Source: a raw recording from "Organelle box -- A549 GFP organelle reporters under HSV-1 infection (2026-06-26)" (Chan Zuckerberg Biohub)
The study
Live A549 human lung adenocarcinoma cells, each well carrying one GFP-tagged organelle marker, were left uninfected or given mCherry-tagged herpes simplex virus 1 (HSV-1) at MOI 3 and imaged by spinning-disk confocal.

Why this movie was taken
It is one of 32 infected fields (wells B4, C4) with this marker, alongside 9 uninfected fields (A4), in a survey of several organelle markers; it was not chosen for what it shows. Top left: GFP-tagged ACTB (actin cytoskeleton), a maximum projection that may not span the cells' whole depth. Top right: label-free phase reconstructed from brightfield, one plane. Bottom left: the virus's mCherry, which fills infected cells, one plane. Bottom right: Hoechst (DNA), one plane. Seven frames, at 0, 3, 6, 9, 12, 15 and 18 h after virus was added; 0.352 µm per pixel. Contrast is fixed, with gamma 0.7 for fluorescence; the brightest parts can saturate. Bleaching, drift and focus are uncorrected. Cells can move, divide or detach unseen between frames, and single planes can miss structures. Fields of one well may overlap and are not independent replicates.

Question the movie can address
Do the actin reporter, cell shape, viral mCherry and DNA stain change over 18 h after virus addition, and if so when and in which cells, compared with uninfected fields?

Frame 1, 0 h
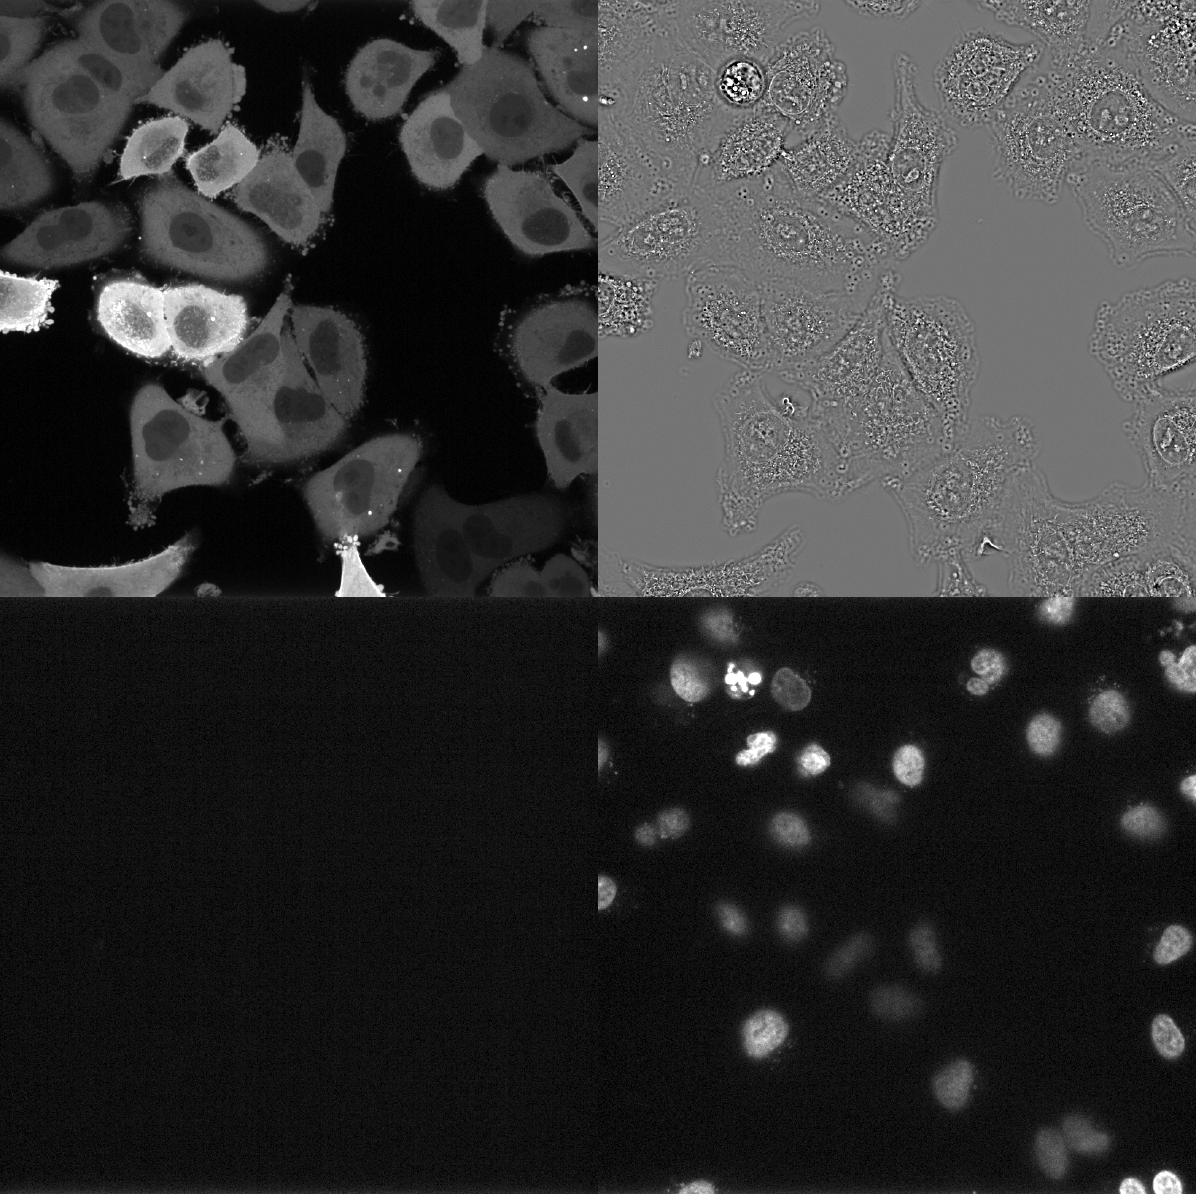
These A549 lung carcinoma cells normally spread flat by balancing actin assembly at the membrane, actomyosin tension and adhesion to the substrate. ACTB-GFP joins both the soluble actin pool and filaments. In other work, HSV-1 entering such cells sends its capsid to a nuclear pore and releases its DNA into the nucleus, where viral genes are expressed in a cascade over hours; infected cells often round up as their cytoskeleton and adhesions are remodelled. The experiment asks when viral mCherry appears, and whether actin, shape and DNA change in the same cells.

At 0 h no cell shows mCherry above background, as expected before viral gene expression, so this is the baseline. Most cells are spread in loose groups with gaps between them. The reporter is mostly diffuse in the cytoplasm and dim in nuclei, with few distinct stress fibres, suggesting that soluble actin dominates the signal. Cells differ greatly in reporter level, probably reflecting expression. Actin-containing blebs or beads fringe many edges, and fine spikes line one concave margin, so neither can later be credited to virus alone. Some nuclei are lobed or paired, while one rounded cell has very bright, fragmented DNA, probably apoptosis that began before infection could act.

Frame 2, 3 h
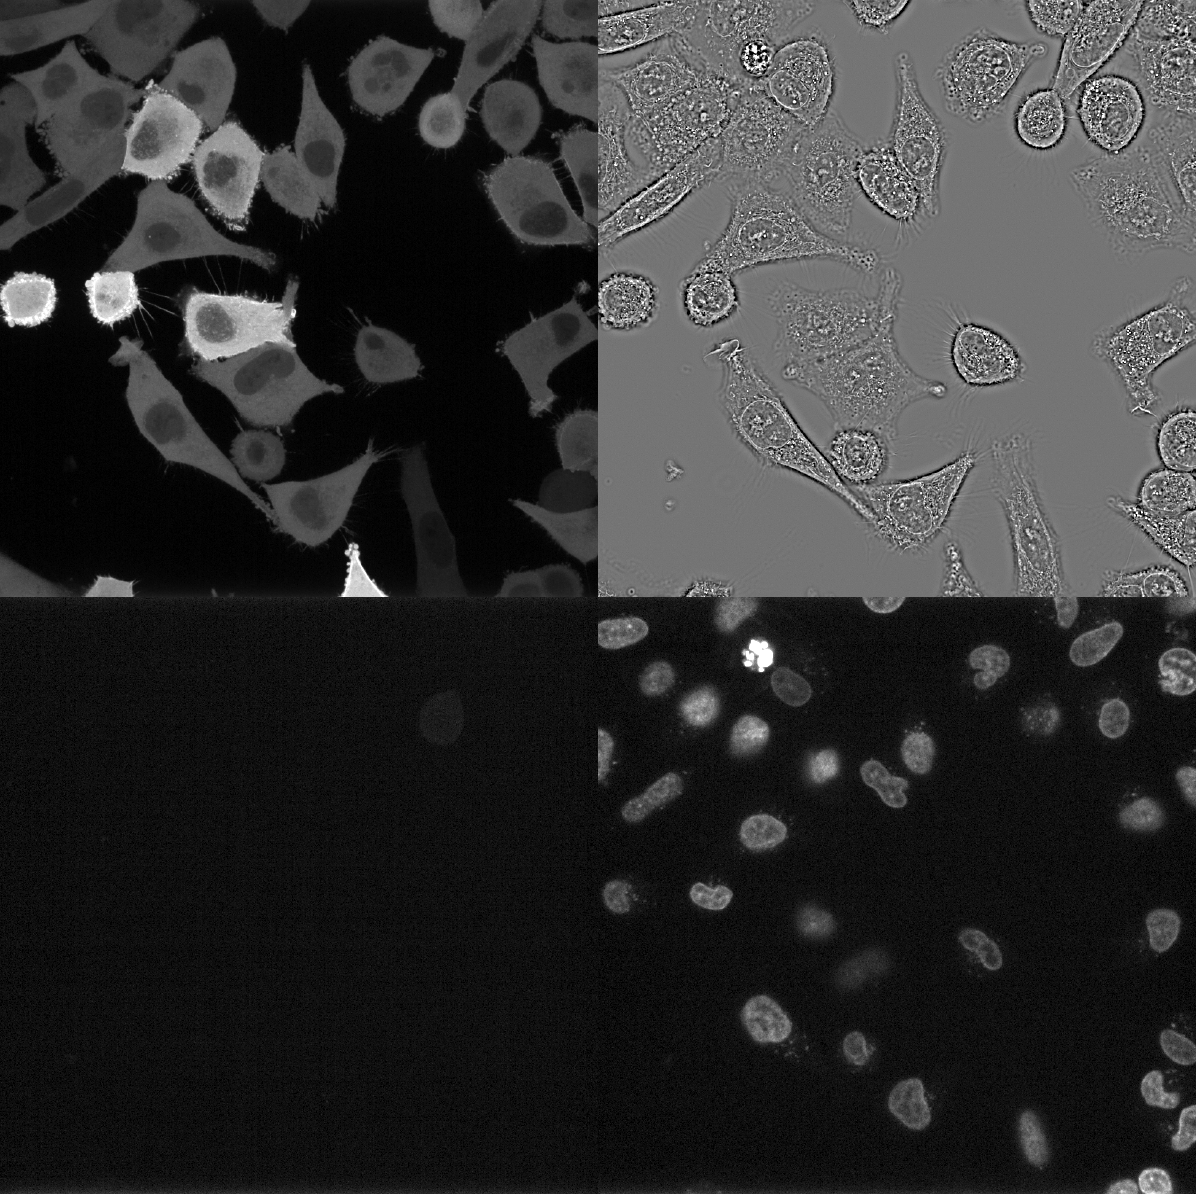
The cells are pulling in their margins, and viral gene expression has just become detectable in one of them. A small rounded cell near the upper right now carries faint mCherry; its actin reporter is compact, fine spikes ring its edge, and its DNA stain is dim and speckled, though a single plane could miss much of a raised nucleus.

Many mCherry-negative cells have changed too: broad, flat cells have become spindle-shaped, angular or round, so cells cover about 45% of the field instead of 58%. The bright pair that touched at 0 h appears separated, one partner now compact, with straight actin-containing threads beside it. These are probably retraction fibres, left attached where actomyosin pulled the edge inward, although some could be filopodia. Fine spikes have largely replaced the beaded fringes on several cells.

Retraction therefore precedes detectable mCherry in most cells. In three uninfected fields cells instead gain ground over the same 3 h, so ordinary motility is an unlikely cause. A second field of this well also retracts, but one in the other infected well does not yet lose coverage. Early infection below detection is now the favoured reading; a response to the inoculum or its handling remains possible.

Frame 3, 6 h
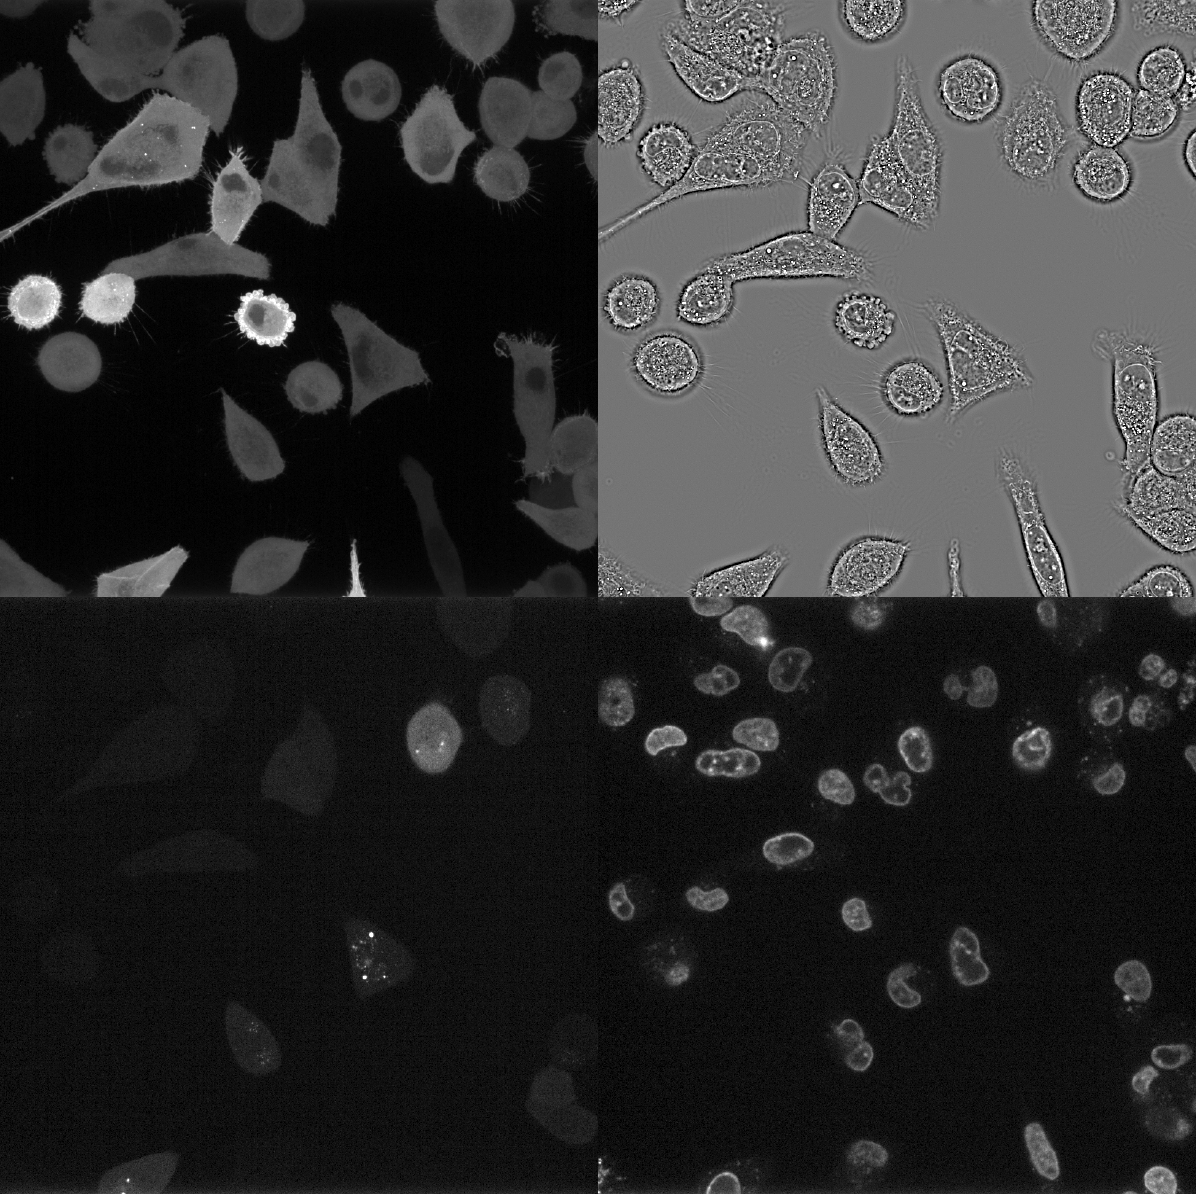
Viral gene expression is now spreading through the population. Several cells carry faint to moderate mCherry, and the brightest is probably the cell already positive at 3 h. Onset is staggered, as expected if cells took up different numbers of genomes or started the cascade at different times; in other work, onset among HSV-1-infected cells varied by more than 3 h (PMC5671993). In a triangular cell and a teardrop-shaped one, mCherry puncta lie within the Hoechst-stained nuclear outline, so they are probably nuclear assemblies of viral protein and not cytoplasmic vesicles.

Rounding still does not track mCherry. The brightest cell, compact at 3 h, now looks flatter and angular, whereas several rounded cells stay dark, including a high-ACTB cell that has contracted and ringed itself with blebs. Cortical tension is probably driving those blebs. Spread cells are fewer and gaps wider, while uninfected cells keep spreading.

Chromatin is changing too: several nuclei, including those of the brightest and triangular cells, show Hoechst-bright rims around darker interiors. In other work, HSV-1 replication compartments push host chromatin outward (PMC6832731). Some mCherry-dark cells show similar nuclei, but none did in three uninfected fields, so infection below mCherry detection may explain them, although the focal plane also differs.

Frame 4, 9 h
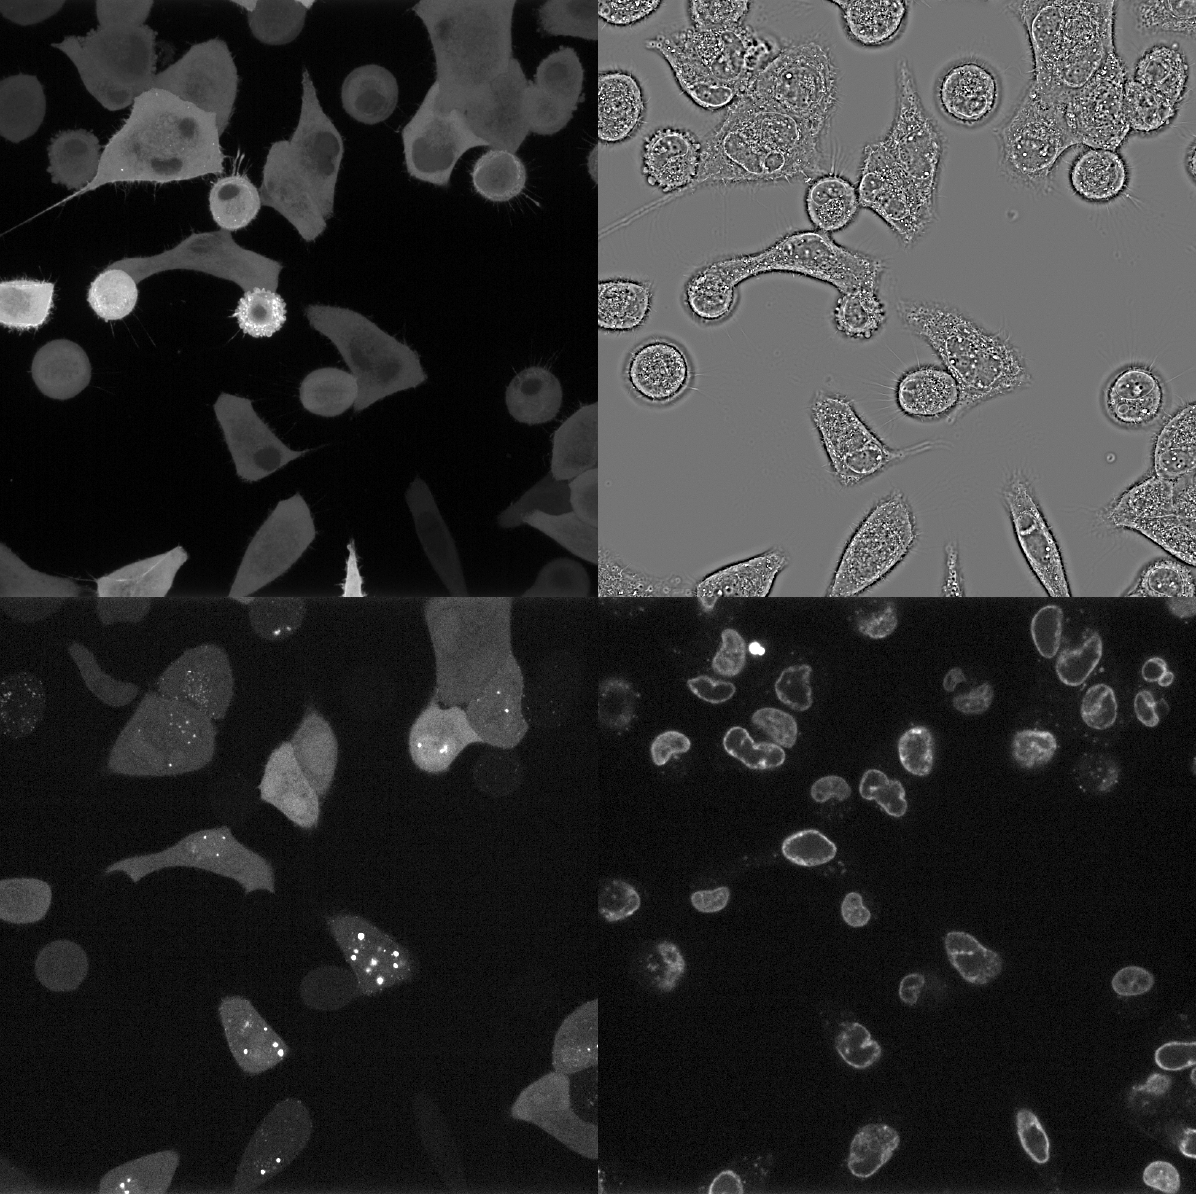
Viral gene expression has now spread to most of the flat cells. A touching pair in the upper middle has gone from faint to clearly mCherry-positive, and the crescent-shaped cell and the upper-left group follow. In the triangular and teardrop cells most large puncta lie inside or at the edge of the nucleus and have grown larger and brighter, so viral mCherry is probably collecting in nuclear protein clusters.

Shape now runs opposite to simple virus-driven rounding. Near the upper right, two rounded, faintly positive cells have spread against the brightest cell, which has lost most of its spikes. Meanwhile two mCherry-dark cells, one spiky and one elongated, have rounded up. Their nuclei show no condensed chromosomes, arguing against mitosis. Rounded cells may be uninfected, blocked or delayed, perhaps because weak adhesion or stress limits expression.

Hoechst-bright rims around dim interiors are now clearer, most strikingly in the crescent. They mark about two thirds of mCherry-positive nuclei but also about half of the dark or barely positive ones, so rims do not follow mCherry cell by cell. Their absence from three uninfected fields at this time is better evidence that infection drives them, probably through growing replication compartments; some dark cells may therefore already be infected.

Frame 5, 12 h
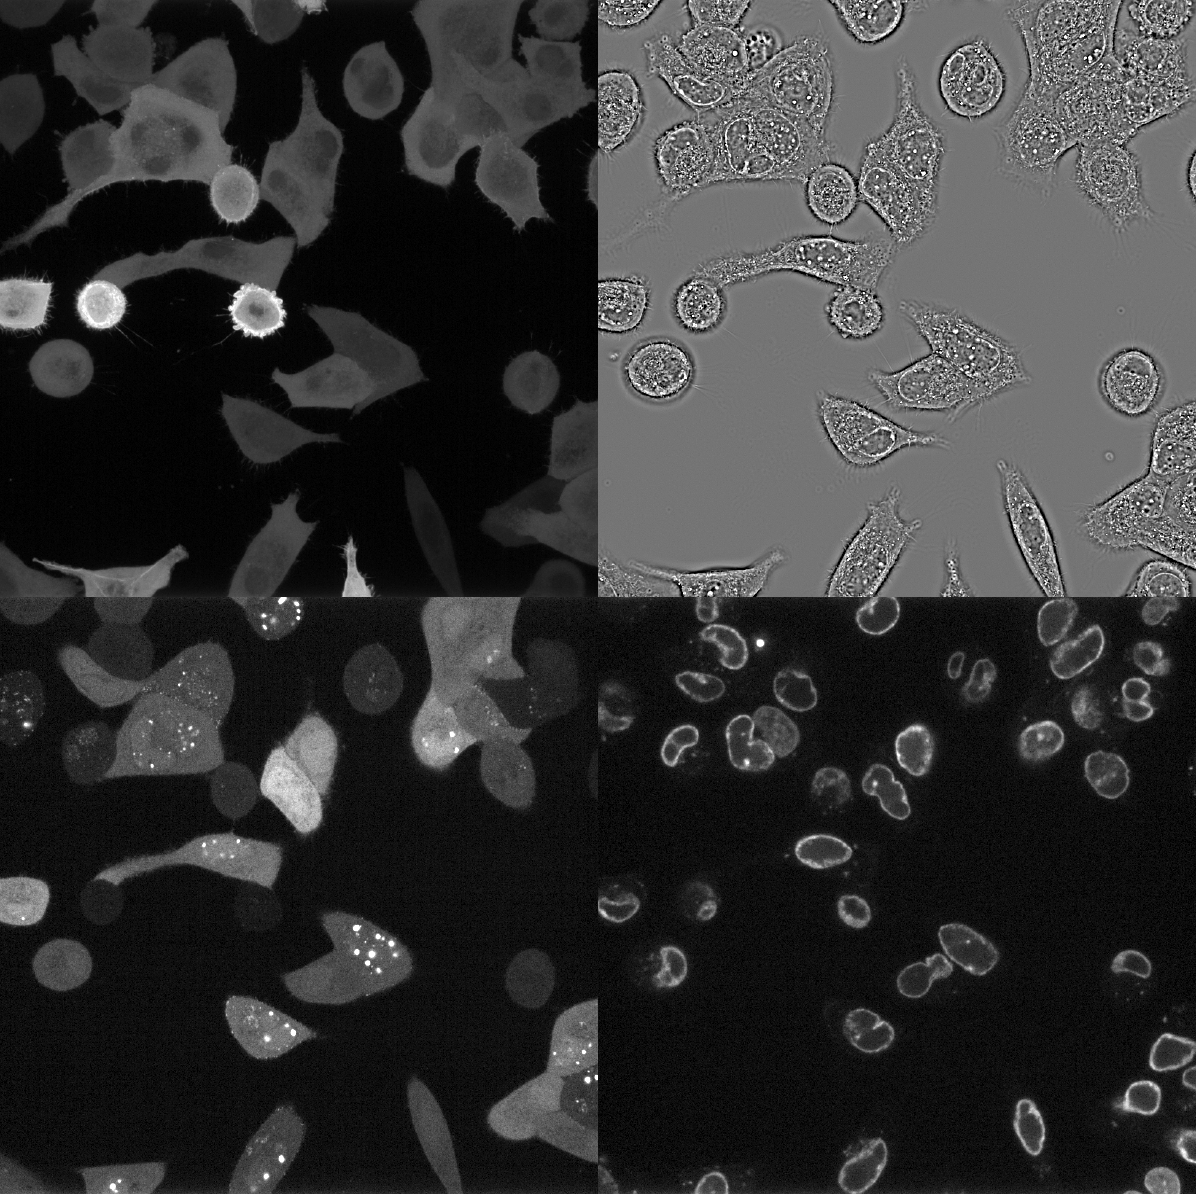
Viral gene expression is reaching the late cells, and several of them are spreading as it does. The round cell beside the triangular one has flattened against it and brightened in mCherry; the spiky round cell below the upper-right group has also spread and turned clearly positive. Adhesion and actin protrusion therefore still work, or recover, during early expression. Several cells that stayed round, including those at the crescent's tips, now show faint mCherry, so the 9 h suggestion of uninfected or blocked cells fits them less well than delay.

The upper-middle pair is now brightest but remains flat. ACTB-GFP has dimmed in the large upper-left cell, while the contracted cells at the crescent's tips stay bright. Uniform bleaching cannot explain that alone; viral host shutoff or thinning could.

Hoechst-bright rims now appear in more nuclei, including the newly spread cells and some round, faint ones. This fits expanding replication compartments, though rims do not scale with mCherry.

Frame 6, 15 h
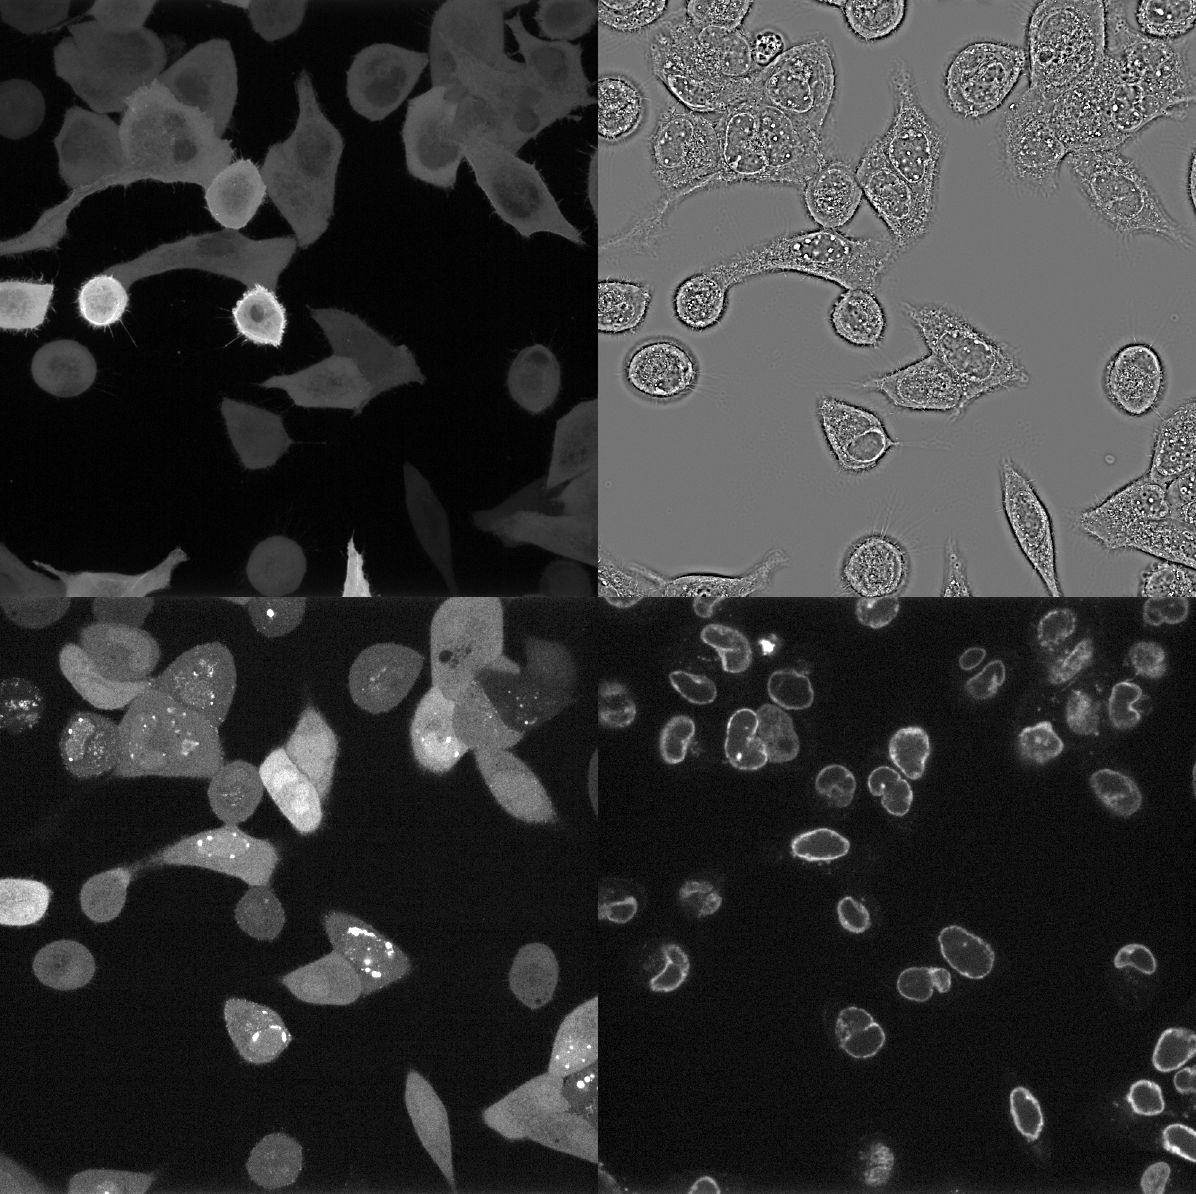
Late cells have now joined viral gene expression: both contracted cells at the crescent's tips, faint at 12 h, carry clear mCherry, supporting delay rather than a block. They remain compact, while the isolated round cell left of the upper-right group is spreading and the spiky cell below that group has elongated.

Retraction has begun in some strongly expressing cells. The teardrop cell has withdrawn its tail, leaving a thin actin-containing thread, and the positive spread cell near the lower edge has apparently become the round one there, fringed with fine fibres. This fits virus-driven loss of tension or adhesion, although cells round for other reasons.

mCherry is reorganising within nuclei. In the triangular and teardrop cells, puncta that lay partly inside the nucleus now form strings and arcs along the inner side of the Hoechst rim, so the viral protein is probably gathering against peripheral chromatin or the nuclear envelope. Diffuse mCherry also favours nuclei, typically about 1.4 times the surrounding cytoplasm, most obviously in the brightest cell of the upper-middle pair. Viral protein in replication compartments could explain this, although nuclear thickness may contribute. Hoechst-bright rims persist, and the teardrop cell's nucleus has enlarged from about 230 to 270 µm² in section.

